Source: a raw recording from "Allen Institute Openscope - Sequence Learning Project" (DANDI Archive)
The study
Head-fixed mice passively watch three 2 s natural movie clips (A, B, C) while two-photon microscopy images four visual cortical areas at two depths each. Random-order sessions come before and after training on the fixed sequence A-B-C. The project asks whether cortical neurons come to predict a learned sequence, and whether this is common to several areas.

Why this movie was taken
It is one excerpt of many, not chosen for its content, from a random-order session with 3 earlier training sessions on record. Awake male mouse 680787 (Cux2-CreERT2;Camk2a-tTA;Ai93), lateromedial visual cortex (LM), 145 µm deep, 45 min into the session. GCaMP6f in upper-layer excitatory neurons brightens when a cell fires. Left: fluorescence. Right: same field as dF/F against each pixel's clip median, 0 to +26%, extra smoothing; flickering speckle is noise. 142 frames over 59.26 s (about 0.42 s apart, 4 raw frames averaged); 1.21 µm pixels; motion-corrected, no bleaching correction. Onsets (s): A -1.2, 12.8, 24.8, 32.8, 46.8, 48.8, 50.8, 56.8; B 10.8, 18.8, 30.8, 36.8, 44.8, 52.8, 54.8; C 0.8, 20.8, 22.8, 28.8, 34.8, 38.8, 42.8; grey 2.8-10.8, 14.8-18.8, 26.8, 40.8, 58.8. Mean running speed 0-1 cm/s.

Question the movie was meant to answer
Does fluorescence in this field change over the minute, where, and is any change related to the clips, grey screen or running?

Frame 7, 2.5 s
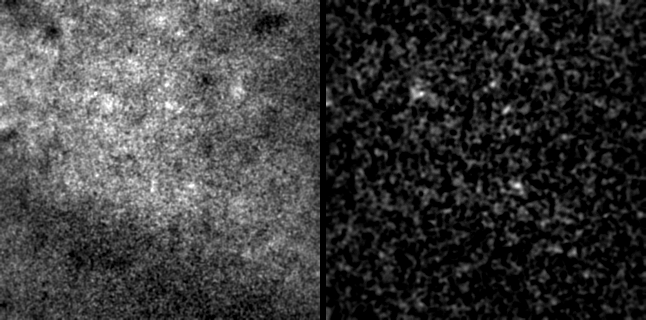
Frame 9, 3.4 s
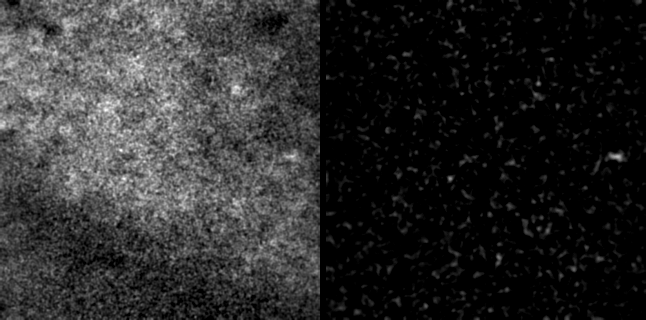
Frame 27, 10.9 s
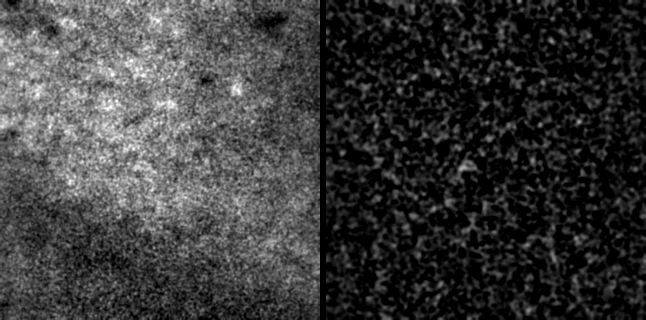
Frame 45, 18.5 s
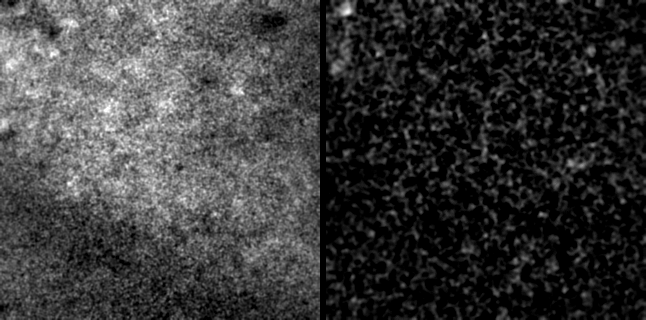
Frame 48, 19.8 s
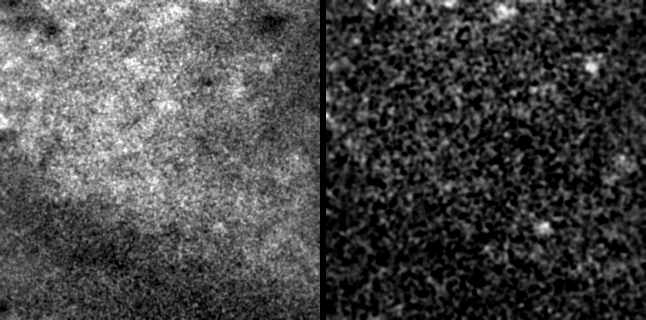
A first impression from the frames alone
The early-C cell responds least when C follows B, the trained transition. In the trained A-B-C order, C is predicted by B. Only two of the seven C clips follow B. At 20.8 s the edge source was silent through the whole clip, and at 38.8 s my notes record it as less bright. The five C clips after A (0.8, 34.8 s), C (22.8 s) or grey (28.8, 42.8 s) gave clear flashes, seen here at 1.7, 23.5, 35.3 and 43.7 s. The two weakest responses would both fall on the B-to-C passes by chance in 1 of 21 arrangements. Weaker firing to an expected image is what expectation suppression predicts, so this cell bears directly on the study's question. My earlier notes only asked whether a violation was needed for firing, not whether prediction lowered it. The pattern was found after the fact in one cell, with two passes. The 20.8 s clip was atypical in other ways, and adaptation by images late in B could do the same without learning.

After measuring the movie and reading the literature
One neuron's missed response is not shown prediction
A mouse visual-cortex neuron that flashed in 6 of 7 showings of one film clip missed one showing in its trained order, but other neurons tuned to that clip responded equally often in trained and untrained order and neurons tuned to the preceding clip also failed just before, so prediction is not shown.

Tests the claim needs: many B-to-C passes, pupil and gaze regression, and the random session before training. None can be run on this excerpt. The test that could be run, whether C-preferring sources respond less after B, came out against it: 10 of 22 responses after B and 25 of 55 after anything else, both 45%.

Seen: one source cut by the right edge of an LM field responds early in clip C, in six of seven showings, and to no other stimulus. The showing at 20.8 s gave only noise and that at 38.8 s was reduced; both follow B. Shift, focus, saturation and frame averaging do not account for the miss.

The ordering is weaker than stated. The first C clip, which follows A, peaked at 17.5%, below 20.8% for the second B-to-C pass, in 18 of 18 ROI variants. By integral the two differ by 0.9 against a noise SD of 1.7. The chance figure is 1 in 21 by integral and 2 in 21 by peak, for a pattern picked afterwards. What remains is one silent pass, two similarly reduced passes (one after A, one after B) and four strong ones.

The miss also had company. In the B clip just before, none of seven B-preferring sources responded, against two to six on other B showings (P 0.014 for any pass). The field was brightest at 19.8-20.2 s and two otherwise quiet sources had their largest transients at 20.2 s. I infer a brief state or gaze event, but its cause is untested. Against it: C-preferring sources overall did not fail at 20.8 s (5 of 11); the three most reliable B cells alone are not significant once any pass is allowed (P 0.18); and one of them also missed at 10.8 s. Plain trial-to-trial variability is the fallback.

Also against my reading: mean response was lower on the trained transition in three of three reliable C cells and three of four A cells, but in none of three B cells. Two of the C cells mainly faded after 30 s.

Other movies do not help. One random movie gave no reliable cell and the other a single C cell, which failed after both A and B. In another mouse's LM training movie, six of twelve C-locked sources never failed in ten B-to-C passes, with no other-order control.

No paper on this dataset was found. The nearest opened paper, PMC8397750, already shows timed movie episodes with variable gain in V1. Expectation effects in V1 are disputed (PMC9981605; PMC10849505). Nothing established here is new. Learned suppression stays at about 6%, adaptation at about 15%.

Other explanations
1. Learned expectation suppression of C after B: about 6%. For: the silent pass and one of two reduced passes are B-to-C; a check ratios for C (3 of 3) and A (3 of 4) are below the other transitions. Against: 10 of 22 v 25 of 55 C-ROI responses, no difference; reliable B cells 0 of 3 lower; a second early-C ROI (21,314) had peak z 6.0 and 5.2 on B-to-C and 1.9-6.7 otherwise; an A-to-C pass is as weak. Another early-C ROI (279,160) is uninformative: 1.5 and 4.8 after B, -0.0 to 16.6 otherwise.

2. Adaptation by late-B images: about 15%. For: needs no learning. Against: does not explain the weak A-to-C pass or silence v partial response; at 18.8 s no B-preferring ROI fired, so little B drive was seen here to adapt from. Not separable from rival 1 without a pre-training session.

3. Movement, focus loss or source leaving the field: under 3%.

4. Frame sampling or saturation: negligible.

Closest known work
Nearest: PMC8397750 (opened). Mouse V1 cells answer repeated natural clips in brief, precisely timed episodes whose gain varies from trial to trial and more from week to week. Same: fixed timing, variable amplitude. Differs: V1, one 30 s clip, emphasis on weeks. What is left as new: nothing established; only the LM example.

PMC10849505 (opened): L2/3 V1 after multi-day ABCD training; no significant prediction error to an unexpected substitution, though omission responses rose. Same: layer and expected v unexpected comparison. Differs: gratings, V1, 250 ms items.

PMC9981605 (opened): larger gain to unexpected gratings in V1, best modelled by adaptation plus expectation. Same direction as the claim. Differs: gratings, V1, within-session prediction.

PMC12803279 (opened): global predictability abolishes response enhancement in V1. Differs: oddball sequences, V1.

PMC4534383 (abstract only): variability shared across visual-cortex cells, relevant to joint misses. PMC8967903 (abstract only): running effects differ across extrastriate areas.

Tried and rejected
Motion, focus, sampling phase, saturation, ROI choice (including ROIs redrawn from weak passes) and background subtraction: none creates or removes the silent pass, but ROI and metric decide whether 0.8 or 38.8 s is second weakest. Slow running alone: rejected, 28.8 s was large at the same binned speed. Cross-transition ratios of reliable cells in this movie: mixed, 6 of 10 lower on the trained transition (A 3 of 4, B 0 of 3, C 3 of 3), too few and confounded by fading. Not runnable here: full-session pass counts, pupil and gaze regression, pre-training comparison.

